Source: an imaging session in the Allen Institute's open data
# Seen in time, answered too late: deep visual cortex in a mouse that stops to lick

The mouse in this session was trained to lick when a picture changed, and on paper it did badly. It missed 55 of 134 changes, and it licked on 15 of the 17 test trials on which nothing changed. Yet its primary visual cortex marked the missed changes as clearly as the rewarded ones, and after nearly every miss the mouse did lick, a fraction of a second past the deadline. It had apparently been running too fast to stop in time.

The same habits exposed properties of the circuit. Premature licks kept postponing the next change, so that one picture could be flashed up to 180 times in a row. Under this monotony a few excitatory cells kept reporting each picture. They began their response to a repeat about as briskly as their response to a change, but then cut it short. A second, almost separate set of cells was active when there was nothing to see.

## The circuit and the experiment

Primary visual cortex receives signals from the eye through the thalamus, chiefly in layer 4. Its excitatory cells excite one another, are restrained by local inhibitory cells, and send the result onward, with layer 5 supplying much of the output to structures below the cortex. This recording, from the Allen Institute, follows 208 excitatory cells 375 µm below the surface, probably near the border of layers 4 and 5. The cells made the calcium indicator GCaMP6f and were imaged 31 times a second. Responses are given as percentage brightening. A "transient" is a distinct jump in brightness and probably reflects a short burst of spikes.

The mouse, a five-month-old female, ran on a disc with its head fixed. A photograph appeared for 250 ms, followed by 500 ms of grey, over and over for an hour. Now and then it was replaced by another from a set of eight, and a lick between 150 and 750 ms later earned water. On 129 occasions a flash was left out. The mouse knew the pictures from 11 earlier sessions. Five minutes of grey screen came before and after the task, and a short film closed the session.

The mesh of axons and dendrites between the cell bodies, the neuropil, brightened with the flashes too, and its light leaked heavily into the cells. With the standard correction, 206 of the 208 cells would seem to respond to changes. The cell responses below have that leak more fully removed, and the neuropil is treated as a signal of its own.

## The cells signal the changes that the mouse misses

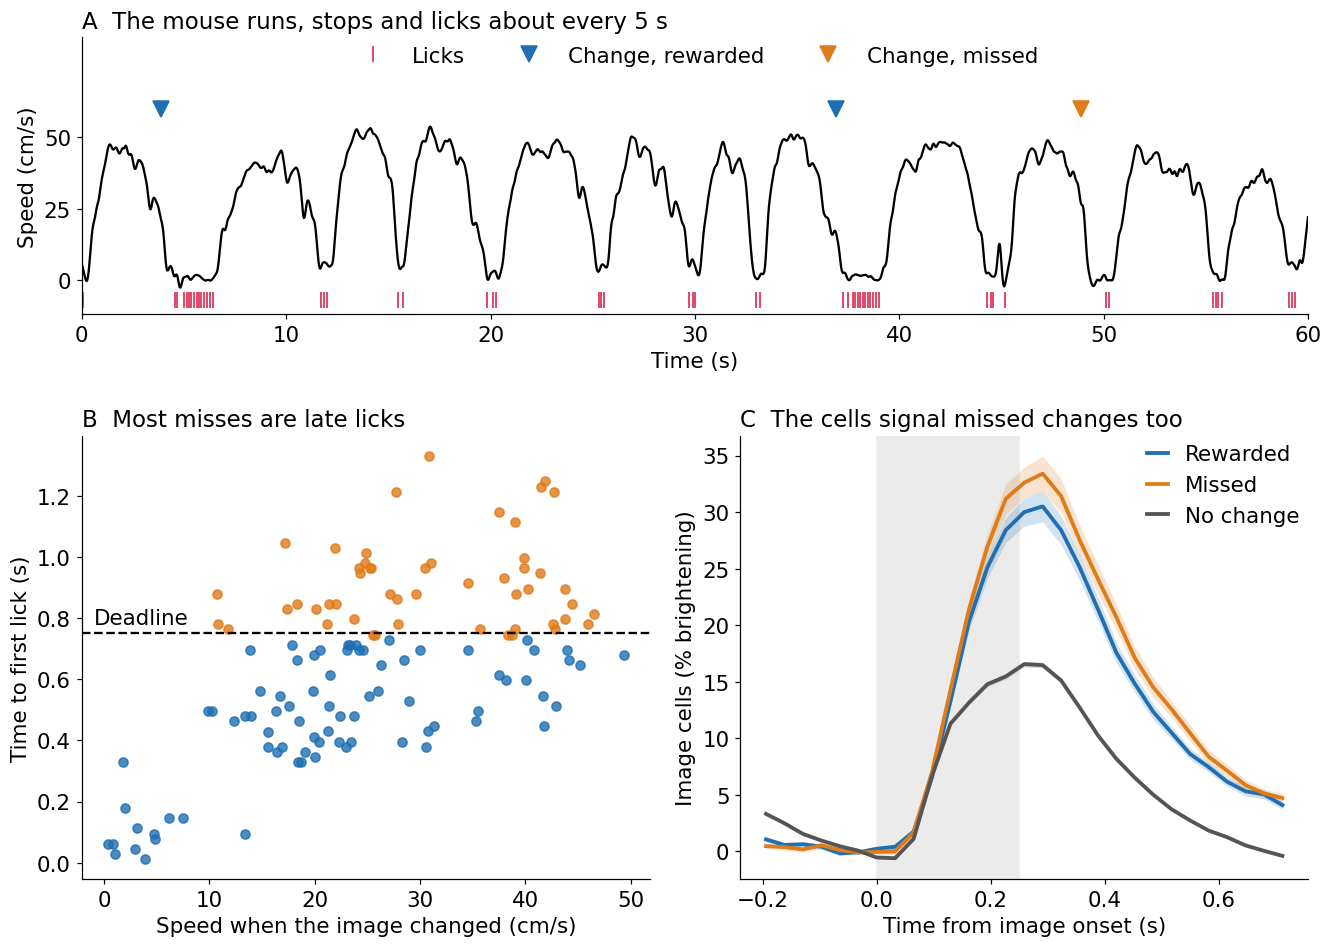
The mouse lived by a rhythm (panel A). It accelerated to about 46 cm/s, slowed, stopped, licked and set off again, typically every 5.2 s. Of its 692 bouts of licking, 81% had no change in the preceding 1.5 s. It hardly ever began licking at speed: 99% of bouts started below 10 cm/s. The rhythm alone would have earned water on about half of the changes, not far short of the 59% that the mouse achieved.

It nevertheless saw the changes. Within about 200 ms of one, it was braking harder than after a repeated picture at the same speed and the same point in its cycle, and the extra braking appeared on about nine in ten misses. When it was running faster than 35 cm/s, it licked within 1.1 s after 79% of changes but only 19% of comparable repeats. Stopping took time, however, and only 36% of those changes earned water. Below 20 cm/s, 84% earned water, although at that speed the mouse was usually about to lick anyway. In all, 51 of the 55 misses were followed by a lick within 1.5 s (panel B), about twice as many as the rhythm would predict.

Cells tuned to the new picture responded at 1.63 times their average repeat response on rewarded changes, and 1.76 times on missed ones (panel C). The slight advantage for misses is explained by running, which strengthened the response. At equal speed the difference was 0.01, with a standard error of 0.06. The population identified the new picture correctly on all 134 changes.

Most misses therefore seem to reflect the time it took to stop. Running appears to do two opposing things here: it amplifies the visual signal, as is well known in mouse visual cortex, and it delays the act that reports the signal.

## A repeat starts like a change but is cut short

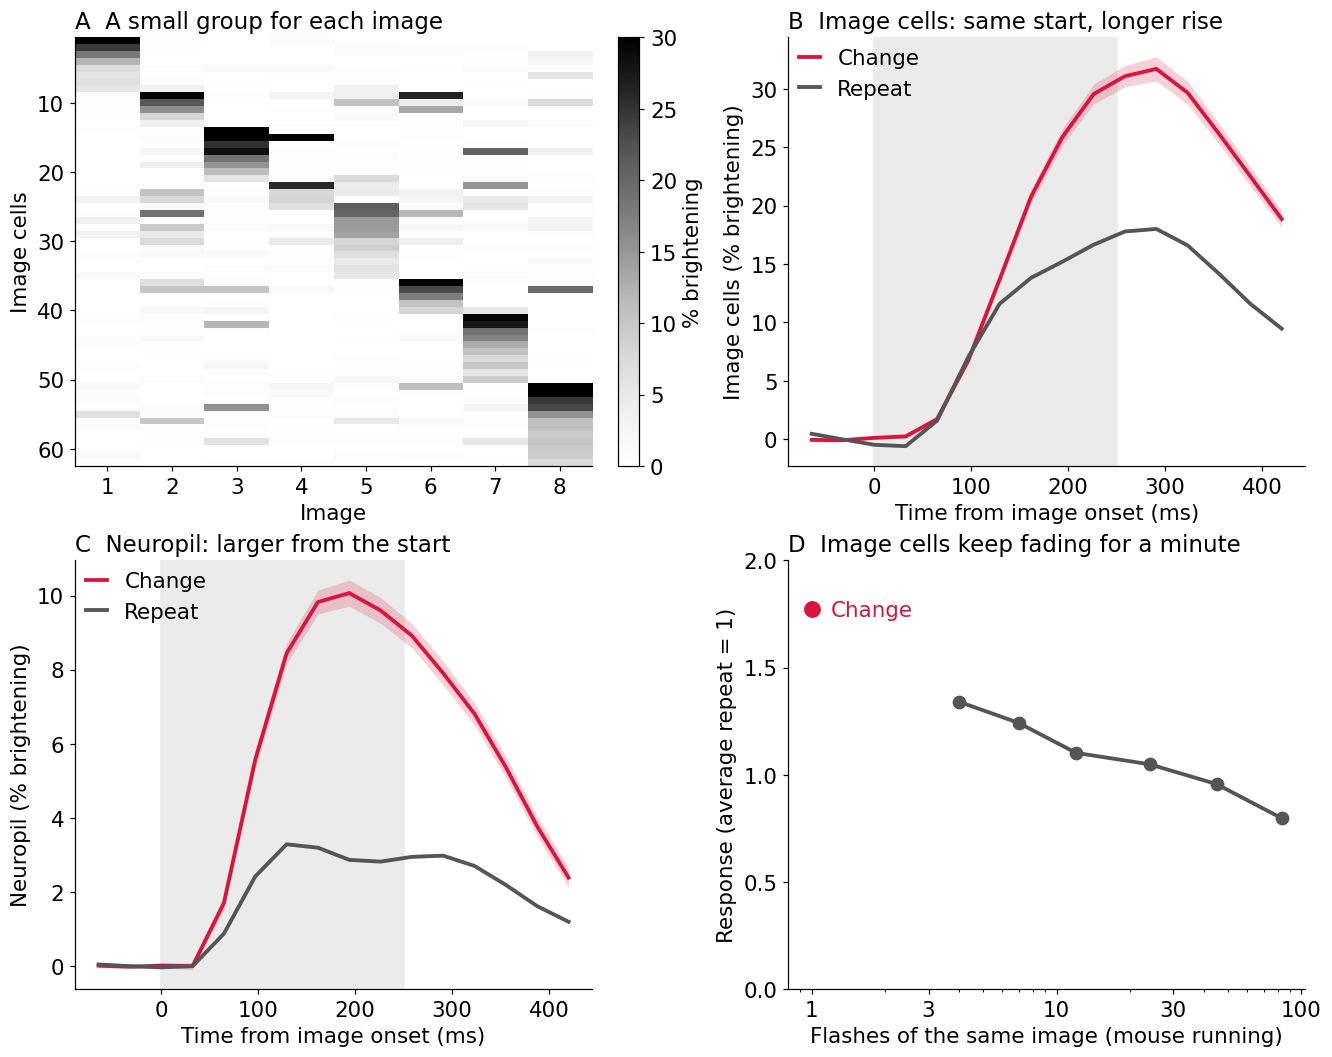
Sixty-two cells, 30% of those recorded, brightened reliably by at least 5% to one or more of the repeated pictures. Of these "image cells", 40 answered only one picture, and each picture had a group of just 5 to 15 (panel A). Preferences were steady: 61 of the 62 had the same favourite in both halves of the hour. Image cells are by definition those that withstand repetition, and at least 20 more cells responded that strongly only when the picture had just changed. Eighteen cells, only two of them image cells, brightened after particular pictures went off. The code was sparse but almost unambiguous, since the population's response to a single flash identified the picture 99.6% of the time.

Image cells responded 1.7 times as strongly to a change as to a repeat. That much is expected. The surprise is when the difference arose (panel B). Between about 30 and 100 ms after onset, the cells brightened by 6.5% for a change and 7.3% for a repeat. The change had little or no advantage, the exact balance depending on how much neuropil light is removed. Between 130 and 230 ms, they gained a further 16.2% for a change and only 5.3% for a repeat. The later rise was larger for changes in 86 of the 91 pairings of a cell with a picture that drove it.

Braking does not explain this, because repeats that the mouse stopped and licked for had the usual small late rise, 5.2%. Calcium still decaying from the previous flash may exaggerate the contrast, but the late rise was also about twice as large as on flashes that followed a long gap.

The neuropil behaved differently (panel C). Its response to a change was already 2.3 times its repeat response within the first 100 ms, and 2.9 times overall. The surrounding tissue thus showed the change one or two imaging frames before the image cells did, although its fine processes may simply report activity faster than cell bodies do.

Other work offers two mechanisms. Synapses that weaken with use can hold a memory of the last picture, and a model built on them reproduces features of the neural responses and errors in this task (Hu and colleagues, 2021). Somatostatin-containing inhibitory cells also help to make cortical responses depend on whether a stimulus is repeated or unexpected (reviewed by Ross and Hamm, 2020). Uniform weakening of the input to the image cells should shrink their first response too, unless even the weakened input is ample to start them firing. One guess is that each cell has a strong, well-matched input that starts it firing regardless, while a broader input from the network sustains that firing only when the picture has changed. Delayed inhibition on repeats would look much the same, and this recording cannot separate these possibilities.

## The memory of a picture deepens for a minute

Adaptation did not settle after a few flashes (panel D above). With the average repeat set at 1, image cells in the running mouse responded at 1.77 to a change, 1.34 to the third and fourth flashes, 1.05 around the twenty-fourth, and 0.80 beyond the sixty-fourth. After the first drop, each doubling of the number of flashes removed about another 0.10. The response fell within every one of the 19 runs that lasted 64 flashes or more. This slow fading did not spare the start of the response, which shrank from about 8% on the fifth to eighth flashes to about 6% beyond the sixty-fourth. It was no general decline of the cells, whose repeat responses grew slightly over the hour, from 0.92 to 1.07.

Interruptions restored only part of the response. After an omitted flash it reached 1.29. After a rapid eye movement it reached 1.15, against 0.96 with steady gaze, and more than twice as many cells outside the picture's usual group became active. Larger movements restored more, from 1.10 for the smallest third to 1.29 for the largest, as expected if a shifted picture reaches fresh synapses. But about seven in ten eye movements came just after a lick, and the neuropil also brightened after eye movements on a blank screen. The thalamus is known to send this cortex a non-visual signal during such movements (Miura and Scanziani, 2022), and that signal may contribute here.

Stopping had the opposite effect: responses were 0.75 when the mouse stood and 1.03 when it ran fast. The second flash of a picture, which nearly always found the mouse standing, drew only 0.78. Because the mouse almost always licked when it stood, stillness and licking cannot be separated.

While the mouse runs, the strength of a group's response thus carries a rough record of how long its picture has been repeating. A fast process and a slower, accumulating one, such as synaptic depression with several recovery times, would produce this pattern. Neither a gap nor an eye movement brought the average response close to that of a true change.

## Gap cells fill the time between pictures

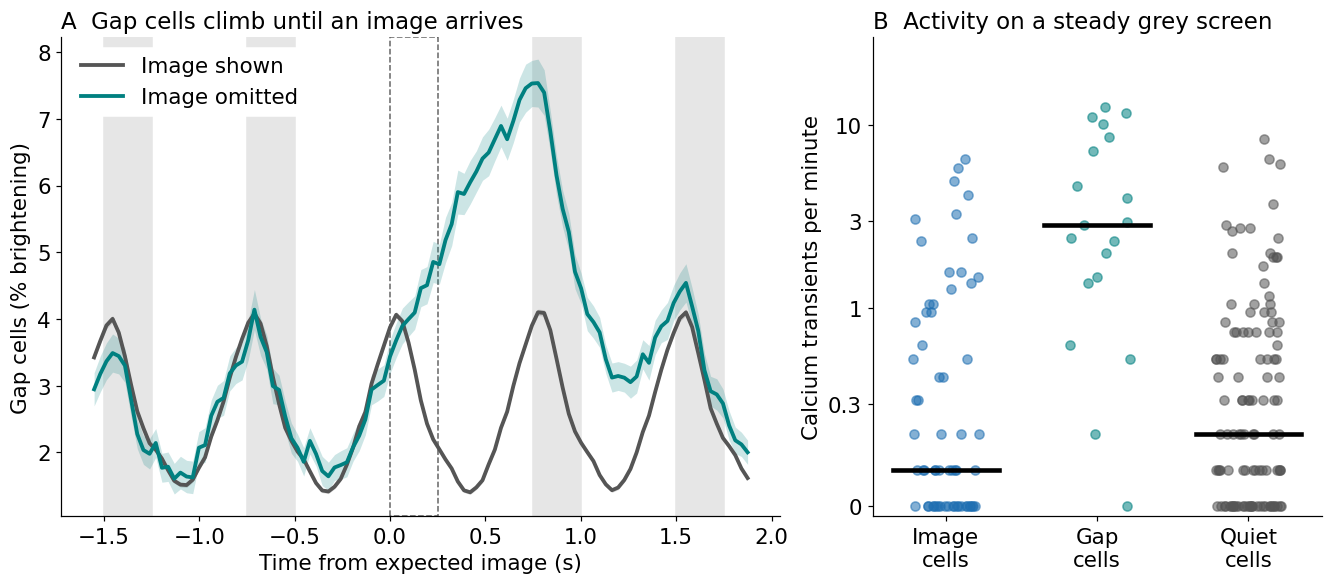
Nineteen cells, 9% of the population, became more active when a flash was omitted. Only one of these "gap cells" was also an image cell. They might be taken for detectors of a broken expectation, but their timing suggests something simpler (panel A).

As a group they climbed during every ordinary grey interval, from 1.4% to 4.1% above baseline, and the next picture knocked them down. When the picture failed to come they kept climbing, to 7.5%, until the following flash ended the rise. No extra response appeared at the moment the picture was due. The slope was 6.3% per second just before it and 6.5% per second just after. The rise also occurred when the mouse did not lick, and running, pupil size and brain movement did not account for it.

The same cells were the most active class on the steady grey screen outside the task, where there was no rhythm to predict (panel B). The median gap cell produced 2.9 transients a minute there, and the median image cell 0.1. Gap cells supplied 34% of all the transients on the grey screen, and the three times as numerous image cells about 20%. Most of the spontaneous activity of this patch of cortex therefore came from cells other than those that reported the pictures.

Probably these cells have a standing drive that each picture suppresses through local inhibition, and their ramp is the recovery. Recovery to a resting level may not be the whole story. Their mean rate during omissions, 9.2 transients a minute, exceeded their mean rates in the grey periods before and after the task, 3.0 and 6.0. In at least five of them, activity during an omission also depended on which picture had just gone off. That leaves room for a rebound from particular pictures or for an effect of the task.

Electrical recordings in this task also find ramps in visual cortex that pass unbroken through the expected onset (Nitzan and Buzsáki, 2025). In the upper layers, imaging found such ramps in VIP inhibitory cells, while most excitatory cells showed little activity during omissions (Garrett and colleagues, 2020). Most of these deeper excitatory cells were quiet then too, but a distinct minority carried the ramp.

## Cells that share a picture are only loosely coupled

Cells that shared a picture tended to share their good and bad flashes. Among well-separated cells in the same group, fluctuations from flash to flash had a mean correlation of 0.09, beyond what running, pupil, gaze, brain movement and the overall neuropil signal explained. The coupling was brief: one cell's response said almost nothing about its partner's response on the next flash (0.005). While pictures that drove neither cell were showing, the correlation of those pairs was 0.002, but the cells were then almost silent and had little activity to share.

On the grey screen only a trace of the grouping remained. Cells that shared a picture had a correlation of 0.014, against 0.008 for image cells that did not. The difference exceeded chance (p = 0.013), but it is tiny. Most image cells hardly fired there, so there was little sign that the circuit rehearsed its familiar pictures when left alone. Members of a group also lay no closer together than other image cells.

Similarly tuned cells in mouse visual cortex are known to be preferentially connected. Such connections, or a shared input, would reveal themselves only when the cells are near enough to threshold to fire. These weak correlations therefore need not mean weak wiring. The mouse also ran through most of both grey periods, so the session says nothing about quiet rest or sleep.

## Unprompted licks come without a false change signal

The mouse's hundreds of unprompted licks offer a test of whether this cortex sometimes produces a false change signal. On average it did not. Repeats that were followed by a lick evoked the same response in image cells as repeats that were not, 1.00 in both cases. At equal running speed they evoked a few percent more, against the 70% that a real change added.

Activity just before a flash did carry some warning. It distinguished an upcoming lick from no lick with a score of 0.72, on a scale where 0.5 is chance and 1 is perfect. But running speed, pupil size and time since the last lick scored 0.86, and adding the cells raised this only to 0.87. Thirty-nine cells changed their brightness ahead of licks, and only two did so beyond what behaviour and brain movement explained. The brain itself shifted in step with the run-and-stop cycle, and that shift alone scored 0.85, so some of these signals may not be neural at all.

The licks were not blind to the screen, however. Of the unprompted bouts, 73% began between 300 and 550 ms after a flash was due, a window that covers only a third of the time. The five-second rhythm is probably generated elsewhere. It appears to prepare the mouse to stop, an ordinary flash then times the lick, and a real change adds a stronger push on the brake. This division of labour is an inference, since nothing was silenced or stimulated.

## A film wakes the quiet majority

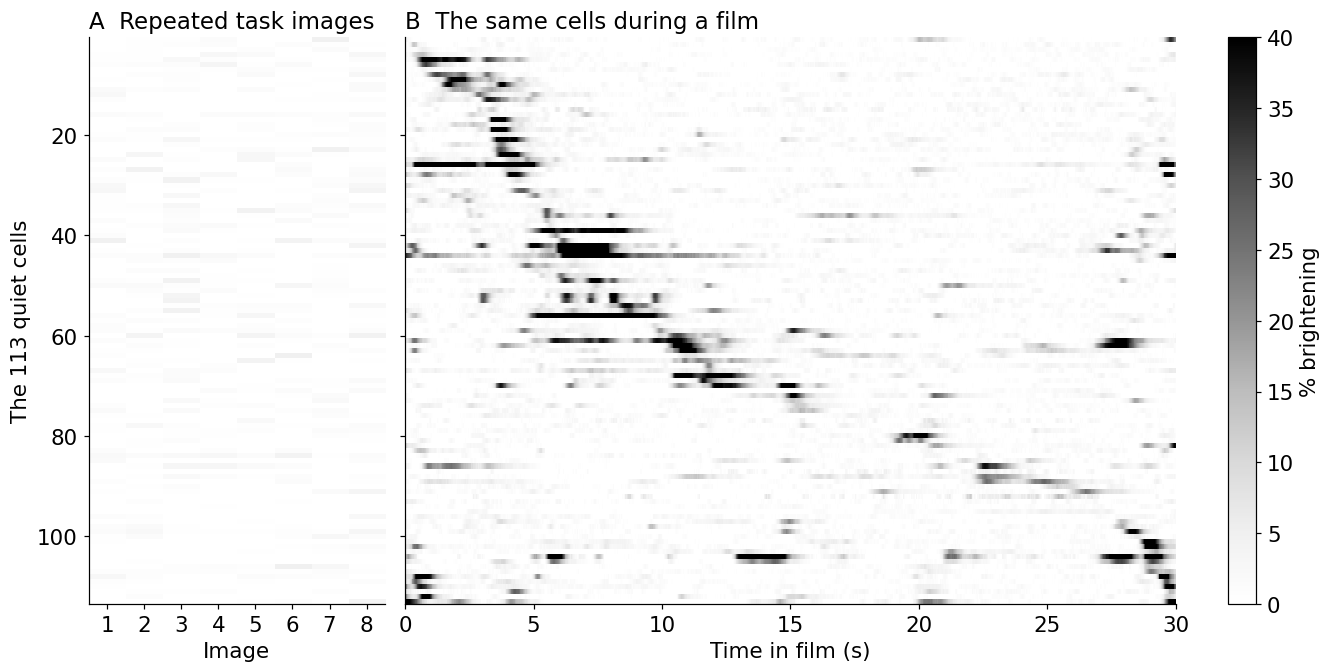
More than half of the cells, 113, were neither image cells, nor cells that followed a picture's offset, nor gap cells. They averaged 0.9 transients a minute during the task, although some responded when a picture first appeared. They were far from unresponsive. During ten showings of a 30-second film, 88 of them brightened reliably at particular moments, and the rate of the whole quiet set rose to 4.0 transients a minute. In the figure, cells are ordered by their peak in half of the showings and displayed for the other half.

The median peak of these film responses was 24%, close to the 27% of image cells that responded to the film. Altogether the film reliably drove 159 cells, 76% of the population, and a cell's response to the task pictures hardly predicted its response to the film (correlation 0.08). The number of transients barely differed, at 3.6 per cell per minute in the task and 3.8 in the film, as image cells and gap cells gave way to the quiet ones. But transients in the film were about 40% larger and lasted about 50% longer, so the summed activity of the population roughly doubled.

The simplest explanation is narrow tuning. Eight still pictures miss what most cells prefer, whereas a film offers motion and hundreds of views. Adaptation and long familiarity may have thinned the task responses further, and the pupil was wider during the film, so these causes cannot be ranked.

## What this session can and cannot show

These results come from one plane in one mouse whose licking was ruled largely by its own rhythm. Calcium imaging misses isolated spikes and blurs timing, and the sizes of the cell classes depend on where the thresholds are drawn. Within those limits, this patch of cortex reported which picture was present, whether it had just changed, and roughly how long it had been repeating. It reported a change equally well whether or not the mouse stopped in time.

